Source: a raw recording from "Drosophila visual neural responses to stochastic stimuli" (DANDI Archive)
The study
The authors alter ion channel expression in single cell types of the fly's motion-detection circuit and ask how the timing of excitatory and inhibitory inputs relates to the speed tuning of motion detection. T4 (light edges) and T5 (dark edges) are direction-selective cells; T4 receives excitation from Mi1 and Tm3 and inhibition from Mi4 and CT1.

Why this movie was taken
It is one of many recordings, here a genetic control going by its label (Mi4 driver, no manipulation; T4T5_GC6f_Mi4), from a living female Drosophila. Two-photon imaging (930 nm) of the optic lobe; T4 and T5 express GCaMP6f, brighter when calcium rises. Left: fluorescence, fixed contrast. Right: dF/F against each pixel's 25th percentile in this clip, -30% (black) to +363.8% (white). The clip covers 0 to 59.69 s, the first 780 of 12762 raw frames, 4 averaged per frame (about 0.31 s apart, assuming 13 Hz; the series header says 3 Hz). Visual stimuli were used in the session, but their content and times here are not stored. Frames appear already motion-corrected, which can leave black margins and jumps; horizontal stripes or uniform flicker are probably stray stimulus light. No bleaching correction; scale not recorded; orientation may be rotated or mirrored.

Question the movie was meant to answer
Does T4/T5 calcium change during the session in a control fly, and if so where and when?

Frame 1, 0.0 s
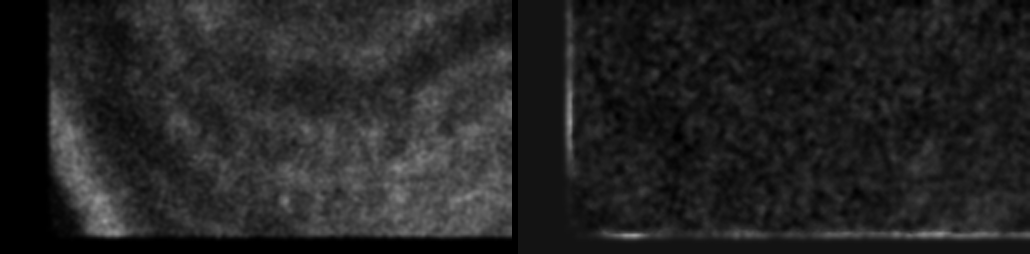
T4 and T5 are the first strongly direction-selective neurons in the fly's visual pathway, and their calcium is what GCaMP6f reports here. From other work, T4 dendrites lie in the innermost medulla layer and T5 dendrites in the outermost lobula layer. Both send axons to the lobula plate, where terminals sort into four layers, one per preferred direction. T4 combines fast excitation from Mi1 and Tm3 with spatially offset, slower inhibition from Mi4 and CT1, so a light edge drives it best when it crosses these inputs in the right order and at a suitable speed. The study alters channels in single input types to shift that timing. This fly apparently carries only the Mi4 driver, so its T4/T5 responses should be the unaltered reference.

At this moment most of the neurons look near their resting calcium. Labelled neurites fill curved bands of neuropil, a broad field and a brighter crescent at its margin, separated by darker zones with fewer labelled processes. The broad field is probably lobula plate and the crescent perhaps a dendritic layer, but one plane cannot settle this. dF/F is low and grainy, with only a slight, patchy rise in the part of the broad field farthest from the crescent, perhaps activity left from before the clip. The bright borders reflect motion correction, not calcium.

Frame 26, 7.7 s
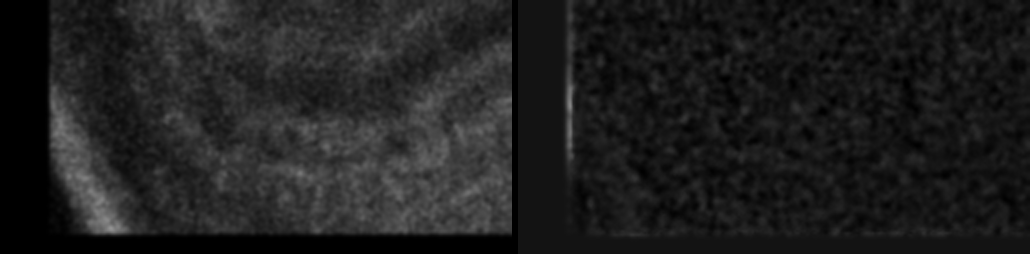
Apart from a weak start, T4 and T5 stay at baseline calcium through these first 7.7 s. One small branched group deep in the broad field, with some bands farther from the crescent, is weakly raised from the first frame, peaks near 0.3 s at roughly 30% dF/F and is gone by about 1.2 s. It is patchy, so it is calcium in particular neurites and not a general rise in light; the recording may have begun just as these cells were driven, or the scan's onset may have startled them. After that no terminal, column or lobula plate layer rises above the grain of dF/F. A brief bright rim along the outer edge of the crescent at about 6.5 s follows its boundary, so it is most likely brain movement that registration did not fully remove.

This quiet fits cells that, in other work, fire little calcium unless an edge moves in their preferred direction: a static or uniform scene gives T4 and T5 no properly ordered input, and inhibition helps hold them down. Probably no effective motion crossed their receptive fields after the first second. Because dF/F is measured against this clip's own low values, a steady tonic calcium level would also look flat.

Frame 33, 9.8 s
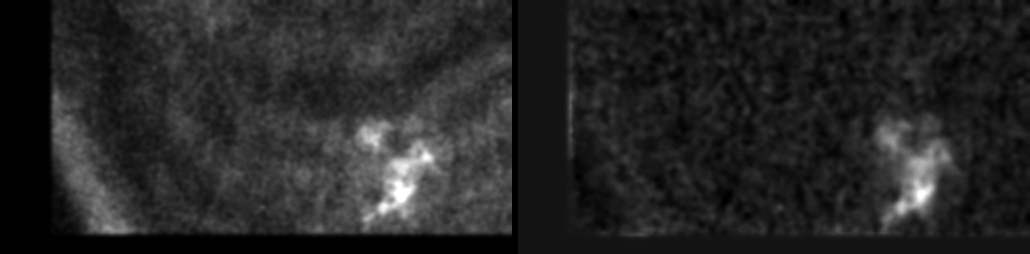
A small group of T4/T5 processes in the broad field has just fired a strong calcium transient, far larger than the weak rise these same neurites showed as the clip began. They are at baseline at 9.2 s, brighten faintly at 9.5 s and are intensely bright at 9.8 s. The same irregular, branched patch strengthens in place instead of spreading, so its processes were probably driven together, with calcium entering through voltage-gated channels as they depolarised. Neighbouring processes and the marginal crescent stay quiet, which argues against tissue movement or stray stimulus light as the source of the patch.

From other work, T4/T5 terminals are arranged retinotopically, so so confined a patch fits motion in a small part of the visual field, where excitation escaped the delayed inhibition. If this is lobula plate, the patch probably holds axon terminals of a few neighbouring columns. The faint background across the field is starting to climb at the same time, perhaps stray light from a brightening screen; if so, a light edge, and therefore T4, is the likelier driver. That is still a guess at this point, and spontaneous activity remains possible.

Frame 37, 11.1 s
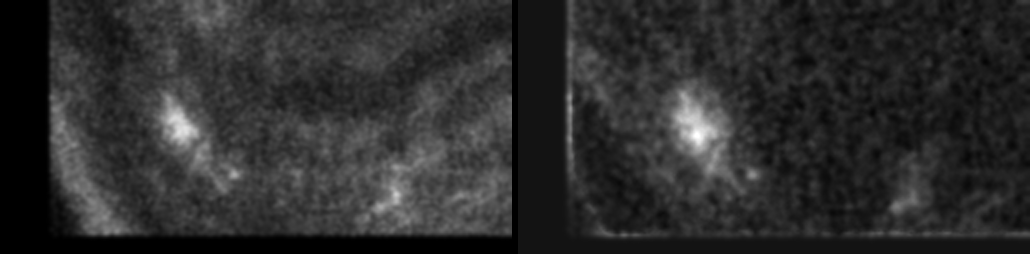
The first group of T4/T5 processes has finished its response, and a second, separate group is now firing. Calcium in the first patch peaks at 10.2 to 10.5 s, falls by 10.8 s and is nearly back to baseline at 11.1 s. Its drive therefore probably ended near 10.5 s, with pumps, buffers and GCaMP6f's own off-rate setting the decay. One side lobe was already fading at 10.2 s while the main branches still rose, so my earlier idea that all its processes were driven together is too simple.

The second patch, an elongated group of neurites nearer the marginal crescent, appears at 10.8 s and is strong by 11.1 s. The processes between stay quiet, so activity jumped instead of sweeping across. This fits motion reaching a different retinotopic position, or a different direction layer being driven. The crescent's edges suggest slight brain movement at 11.1 s, too small to explain the new patch.

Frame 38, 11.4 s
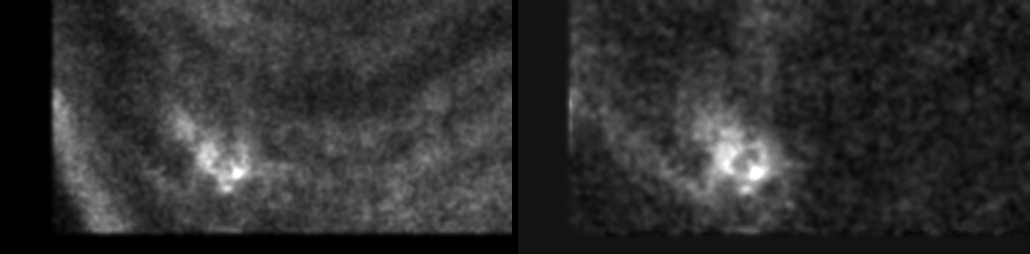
Calcium activity in the second group has moved on to neighbouring T4/T5 processes, deeper into the broad field and away from the crescent. The processes that led at 11.1 s have dimmed but not emptied, while those along the group's faint tail now dominate. A small spot already weakly active there has become one of the brightest points, so these neurites were being recruited before the first ones faded. The slight frame shift is much smaller than this displacement.

The crescent has joined in: calcium rises by about half at one end of it, while the rest of its length is still near baseline. It is a separate labelled band, so the same stimulus is probably reaching a second compartment of the cells, possibly their dendrites.

The ordered handover in the broad field fits an edge crossing adjacent retinotopic columns, each excited in turn and then released or inhibited. So although activity jumped between the two groups, within this group it advances locally; two independently timed inputs could look similar. The original patch has returned to near baseline.

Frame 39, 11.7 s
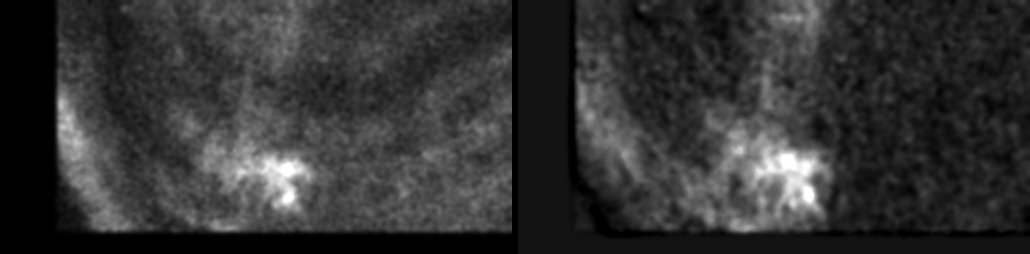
The T4/T5 response keeps advancing through the broad field, in the same direction away from the crescent. Processes that dominated at 11.4 s have dropped to a weak residue, while a branched cluster just ahead, near baseline then, now carries the strongest calcium. A third step in sequence makes retinotopic handover by a moving edge more likely than two independently timed inputs. The dim trail probably combines calcium clearance with the sensor's slow release.

Far across the broad field from this cluster, a weaker group of neurites that was faint at 11.4 s has also strengthened and shifted the same way. One long edge crossing many columns together would explain this parallel advance.

The crescent is responding too, and its calcium is spreading along its length. Its leading end has nearly doubled, the middle is up by about half to four fifths and the far end has barely changed; a thin band just inside it also rises. The dark rim shows a small tissue shift, but a shift cannot double the brightness of the crescent's brightest neurites. A band that lights up from one end while the broad field is swept fits a second retinotopic map of the same edge, perhaps the dendritic layer.

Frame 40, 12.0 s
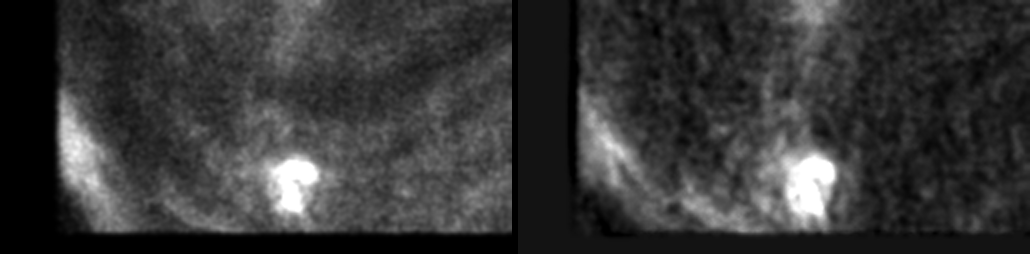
T4/T5 calcium has now concentrated in the leading processes of the travelling response. The scattered branches of 11.7 s have given way to a compact, intensely bright patch. It overlaps their leading half and reaches slightly farther from the crescent, while the trailing branches have dropped to a weak haze. The forward step is small this time, so the main change is stronger calcium in processes already recruited. They probably received continued drive faster than pumps and GCaMP6f's off-rate could lower the signal. An edge lingering over these columns would do this, as would several neighbouring terminals firing together; saturation hides any differences within the patch. The distant group stays active, more compact and slightly farther along, still consistent with one long edge.

The crescent is near the height of its own response. Its middle has risen to about two and a half times its resting fluorescence, the end that led has stopped rising and the other end is only beginning, so the wave is travelling along it. The thin band inside it is strongly raised as well. Dendrites spread along an input layer and driven column by column would look like this.

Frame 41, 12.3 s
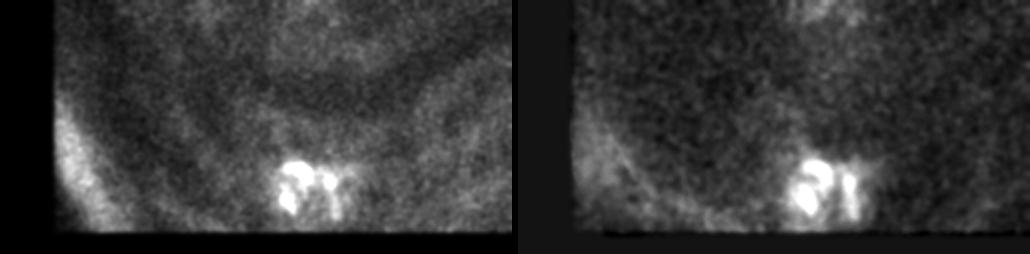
The T4/T5 response has taken another step through the broad field, recruiting a separate elongated process just ahead of the compact patch. This neurite was near baseline at 12.0 s and now carries strong calcium along its length, so if an edge was lingering over the previous columns, it did so only briefly. A dimmer gap separates old from new, as expected if discrete terminals or terminal clusters of neighbouring columns are driven in turn, with no continuous spread through the tissue.

Behind it, the compact patch has begun to clear. Its margins have dimmed and it now resolves into a curved and an oval profile, both still intense, which supports several adjacent terminals having fired together. Their overlap with the new process probably reflects GCaMP6f's slow decay as well as overlapping drive.

The distant group, slightly weaker, also extends farther the same way, still compatible with one long edge. In the crescent the end that led is already clearing, from about +97% to +57%, while the far end is still rising, to about +53%. This handover along the band keeps pace with the one in the broad field, as expected if one edge drives both.

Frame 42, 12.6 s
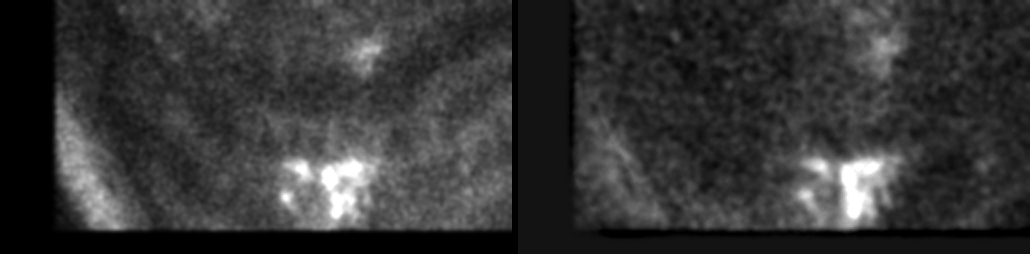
The lead in the T4/T5 response has passed to the elongated process recruited at 12.3 s, while the terminals behind it are being released. That process stays in place but is now intensely bright along its whole length, and a side branch reaching farther from the crescent has joined it, with fainter parallel neurites beyond just starting to rise. The curved and oval profiles have fallen from saturation to small remnants within about 0.3 s. A drop this fast suggests their drive ended around 12.3 s, perhaps helped by delayed inhibition upstream, and that GCaMP6f's off-rate blurs the handover only modestly. Out-of-plane movement could exaggerate the fall, but the neighbouring process brightening in place makes movement a poor explanation for the whole change.

The distant group has advanced too: its calcium now peaks in a compact cluster ahead of its earlier site, roughly level with the near front. That strengthens the case for one long edge driving both. The crescent is clearing behind its own wave: the end that led is back within a fifth of rest, while the far end is only now at its peak, about 63% above rest and some 0.6 to 0.9 s later.

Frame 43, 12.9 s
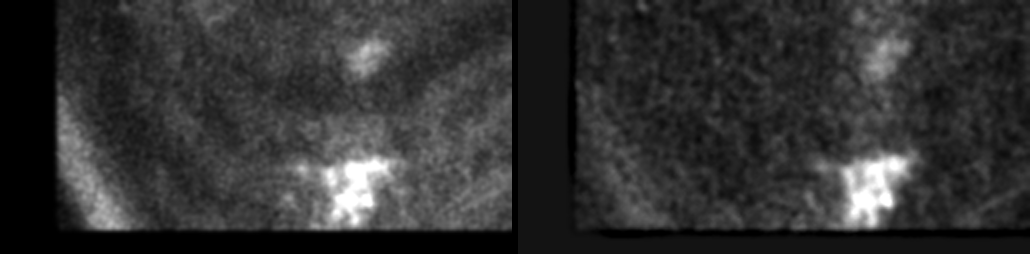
The faint parallel neurites that were just starting to rise at 12.6 s are now firing strongly, so the T4/T5 response has advanced again by recruiting processes already weakly active. They form a branched network with bright swellings at both ends, and its leading tip lies farther from the crescent. The elongated process that led at 12.6 s is unevenly active: its upper part has dimmed in place while its lower part remains intense and merges with the new neurites. Probably different terminals overlap there, so I was too quick to treat it as a single process.

The curved and oval profiles have almost cleared, confirming that their drive had ended. The active zone now spans several neighbouring processes, as expected if the next columns are excited before calcium in the last ones has fallen.

The distant group stays active but moves little, and a faint rise lies between it and the near front. One long edge still fits, though the two sites do not advance in perfect step.

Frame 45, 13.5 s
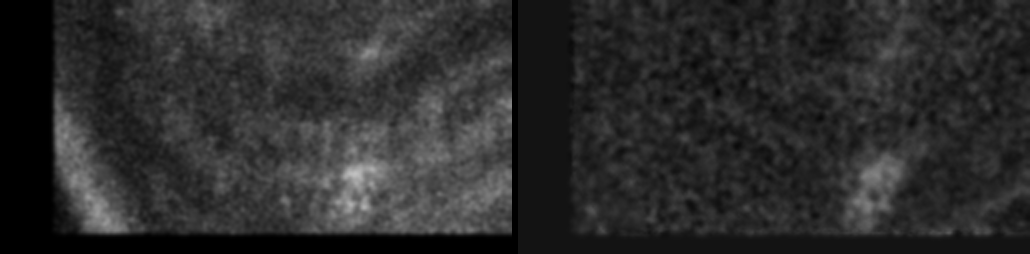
The travelling T4/T5 response has stopped advancing and is now collapsing where it stood. Across the near group, calcium drops from saturation at 12.9 s to moderate at 13.2 s and a weak residue at 13.5 s, with no new process firing ahead. The short extension toward the crescent clears first, while one small swelling stays brightest at 13.2 s before it too fades, so terminals probably differ in when their drive ended or how much calcium they had gathered. The rest is calcium clearance plus GCaMP6f's off-rate.

The distant group fades over the same 0.6 s, suggesting that both lost a shared drive. The edge probably stopped, vanished or left the part of visual space represented here, although activity could continue outside this plane. Labelled neuropil ahead remains quiet, so the response did not simply run out of tissue. The frame shifts by 13.5 s, but most of the dimming came before that, so movement is not the main cause.

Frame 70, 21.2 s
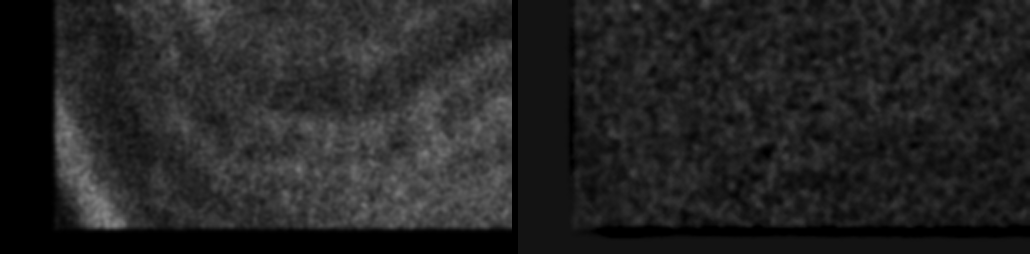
T4 and T5 have returned to resting calcium and stay there to 21.2 s. The residue of both active groups is gone by 14.8 s, so calcium clearance and GCaMP6f's off-rate need little more than a second after 13.5 s to finish. No patch re-ignites and no afterdischarge appears, which suggests these neurons follow their input closely instead of sustaining activity themselves.

The field has not gone back to its earlier brightness, however. A background offset that grew during the bout persists through this quiet, adding nearly the same amount to dark zones with few labelled processes as to densely labelled neuropil. Tonic calcium or tissue movement would follow the labelling, so this is most likely stray light from a stimulus screen that is brighter than before. The screen therefore probably went from dark to light while the neurites fired, which fits a light edge moving across it and T4 as the main source of the response. T5, in other work, answers dark edges (PMC7069908).

The labelled layers are still in view, so the silence is physiological: a bright but unmoving screen gives T4 nothing to respond to. Inhibition after the edge cannot be judged, because GCaMP6f reports it poorly in quiet cells.

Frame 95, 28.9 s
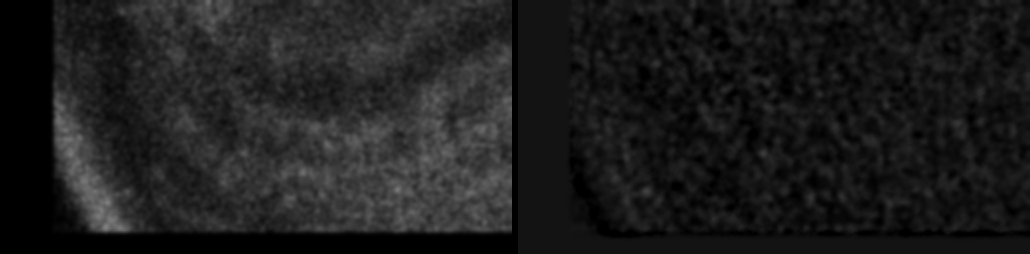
T4/T5 neurites have fired a second bout of calcium and returned to rest. A faint rise at 22.8 s becomes an elongated group on the crescent-facing side of the broad field at 23.1 s. Activity then passes step by step from neurite to neurite away from the crescent, two-lobed at 23.7 s, strongest at 24.0 s, in a last cluster at 24.9 s, and gone by 25.5 s. It follows the same arc of neuropil as the first bout's main wave, in the same direction and at about the same pace, so the same band of columns was driven in order again.

The background offset falls across this bout, from about 21.5 to 26 s, and settles at its level before the first bout. The screen has probably darkened, so this sweep was most likely a dark edge, with T5 as the main responder. T4 and T5 terminals of one preferred direction share a lobula plate layer in other work (PMC7069908, PMC5582866), which would explain why light and dark edges use the same arc here.

The crescent does not respond this time, although the tissue shifts about as much as before. A band that answers the light edge and not the dark one fits T4 dendrites in the innermost medulla layer. The branched group that opened the first bout also stays silent.

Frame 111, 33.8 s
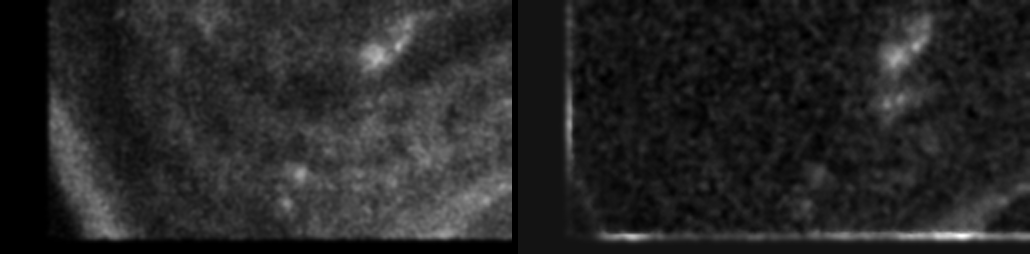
T4/T5 neurites have begun a third bout of calcium activity, this time in several separated groups. By 33.8 s a two-lobed group beside the darker zone is clearly active, after a first faint trace at 33.5 s, with a weaker branched group within or just across that zone. The weaker group is faint in raw fluorescence but clear in dF/F, as expected from sparsely labelled neuropil with a low baseline. Two small spots deeper in the broad field also brighten modestly.

The earliest sign lies elsewhere: a band far from the original crescent begins to rise at 33.2 s and is about 45% up by 33.8 s. It brightened during the first bout as well and does not do so when the tissue shifts at rest, so it is probably responding, though some out-of-plane movement cannot be excluded.

So many sites rising within about 0.6 s fits an extended or multi-edge stimulus reaching several retinotopic positions or layers. The background offset has only just begun to climb, so it is too early to call this a light edge. The bout starts about 10 s after the second, against nearly 14 s before, but the delay within one plane depends on where each edge enters. The original crescent is still quiet.

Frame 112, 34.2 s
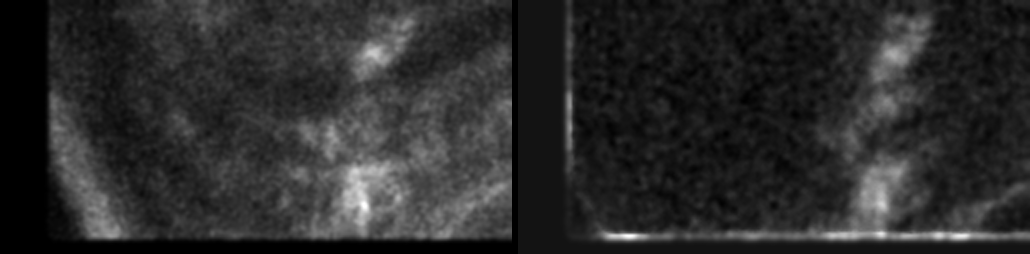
The third bout has widened sharply: within about 0.3 s a large, branched group of T4/T5 neurites deep in the broad field goes from near baseline to strong calcium. It does not grow out of the two small spots noted at 33.8 s. Those fade while neurites just beyond them, farther from the crescent, light up, so drive passed quickly between neighbouring processes there.

Meanwhile the two-lobed group stays active with its calcium spread more evenly, and the weaker group extends toward the new one. Together they form a broken strip that runs across the layers, through the darker zone and into the broad field. The strip lies about where the first bout's two fronts ended, and the deep and two-lobed groups partly match the processes active then. One long edge driving aligned columns could explain this, as could several direction layers, or T4 and T5 in different neuropils, responding to the same place in visual space.

The crescent holds its position and is barely changed, with at most a slight rise at the end that responded last in the first bout, so tissue movement cannot account for the new group. The far band's rise is already fading, as a brief response there would.

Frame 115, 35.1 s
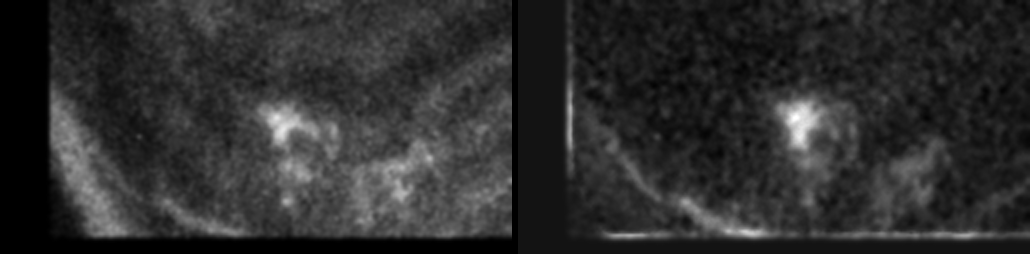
Calcium activity in T4/T5 is passing from group to group, with each one held only briefly. The two-lobed group fades by 34.5 s, just as the deep branched group peaks; that one then dims to a residue by 35.1 s. The weak branched group meanwhile sharpens into two discrete profiles, broadens toward the crescent at 34.8 s, and by 35.1 s its leading processes carry the strongest calcium, leaving a faint curved trail.

This stepwise recruitment again fits successive retinotopic columns being driven and released, but now it heads toward the crescent. It also runs in neuropil deeper inside the curve than the arc used by the first two bouts. Terminals of opposite preferred directions lie in different lobula plate layers in other work (PMC7069908), so an edge moving the other way probably drives another layer here.

The crescent is responding again. Its calcium rises first, by about 40%, at the end that came last in the first bout, and by 35.1 s has spread along its length to the end that led then. The thin band just inside it rises strongly too. Both reverse or repeat a pattern already seen with a light edge, and the background offset is climbing once more, so this is probably T4 answering a light edge.

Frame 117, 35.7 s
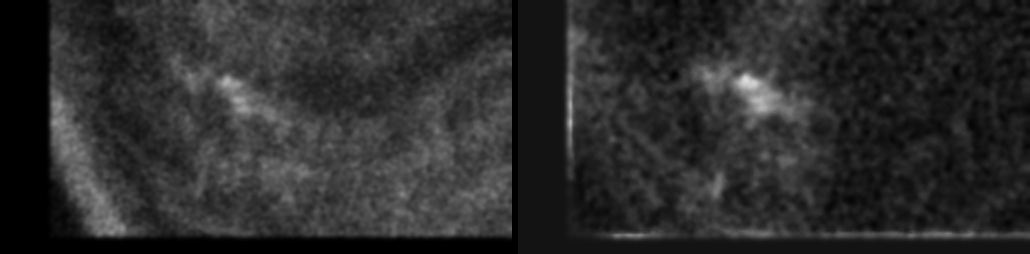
The third bout has narrowed to one travelling group of T4/T5 neurites, still advancing toward the crescent. At 35.4 s its calcium spreads into a broader, weaker patch with a new branch on the crescent-facing side. By 35.7 s it gathers into a compact bright spot ahead of the old site, with a dimmer tail behind and a separate faint cluster farther forward. As in the first bout, new processes are recruited before the previous ones clear, which fits successive columns being driven, but here in the opposite direction and in a deeper band of neuropil. A lobula plate layer of opposite preferred direction is the most likely explanation.

The deep branched group falls to near baseline by 35.4 s and does not re-ignite, so its drive ended first.

The crescent completes its own reversed sweep. The end that began has cleared by 35.4 s, while the opposite end is at its peak, about 37% above rest, at 35.7 s. The thin band inside it fades over the same interval. The crescent and the broad field reverse together, so both probably map the same moving edge. The background offset is still rising, as expected if the screen is brightening.

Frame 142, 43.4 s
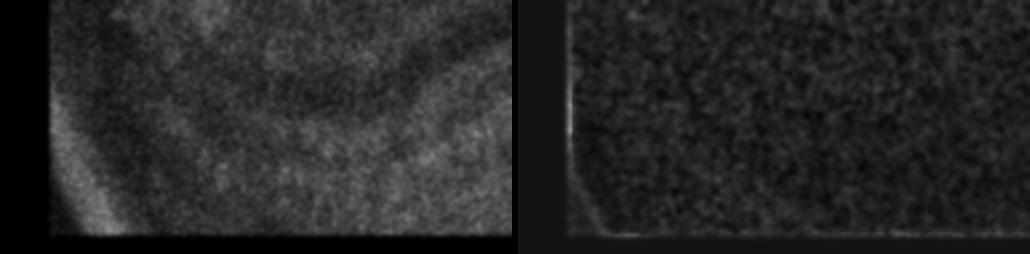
The T4/T5 wave of the third bout takes one more step toward the crescent before it ends. At 36.0 s calcium peaks in a compact group farther along, where only a faint cluster had been active, so that cluster was recruited in its turn. By 36.3 s activity has moved slightly farther and dimmed, and at 36.6 s it is gone, as quickly as the first bout collapsed. The crescent and the thin band inside it are back at rest by 36.0 s.

One small echo follows. At 37.2 to 37.5 s the branched group that opened the first bout brightens weakly, by roughly a fifth, then falls silent. It fired before the main wave when the wave moved away from the crescent and fires after it now that the wave is reversed, so its columns may lie beyond the wave's crescent-side end in visual space.

From 38 to 43.4 s the neurites rest in every frame, with no afterdischarge. The background offset stays high and uniform, as it did after the first bout, so the screen is probably light again and still. The third bout, like the first, therefore coincided with brightening and was probably driven mainly through T4.

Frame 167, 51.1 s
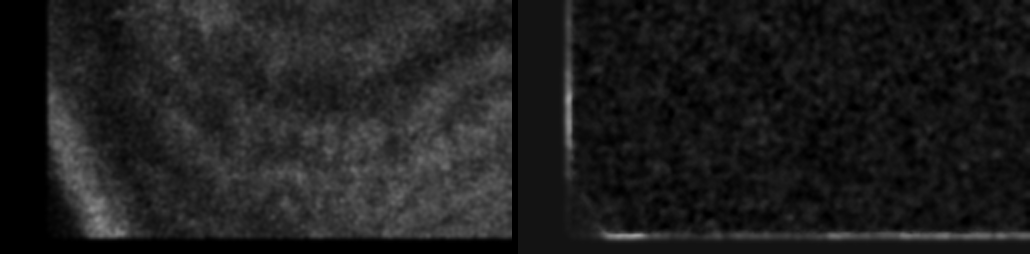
T4/T5 neurites have fired a fourth, weaker bout of calcium and returned to rest. It starts as a faint strip across the layers at 46.2 to 46.5 s and becomes a compact group beside the darker zone at 46.8 s. Activity then moves toward the crescent step by step, with the brightest neurites farther along at 47.4, 47.7 and 48.0 s, and dissolves into a broad, faint rise that is gone by about 49 s. A broken strip of weaker activity, from neuropil beyond the darker zone to the broad field's far margin, travels with it, as one long edge crossing aligned columns would produce.

This wave uses the same deeper band of neuropil and the same direction as the third bout. The background offset holds until about 48.3 s and then falls back to its low level by about 50 s, so the screen darkened and this was probably a dark edge seen by T5. Two directions, each with a light and a dark edge, now map onto two bands of neuropil, as expected of lobula plate layers shared by T4 and T5.

The crescent again ignores the dark edge. The lower overall dF/F afterwards is the lost stray light, not reduced resting calcium.

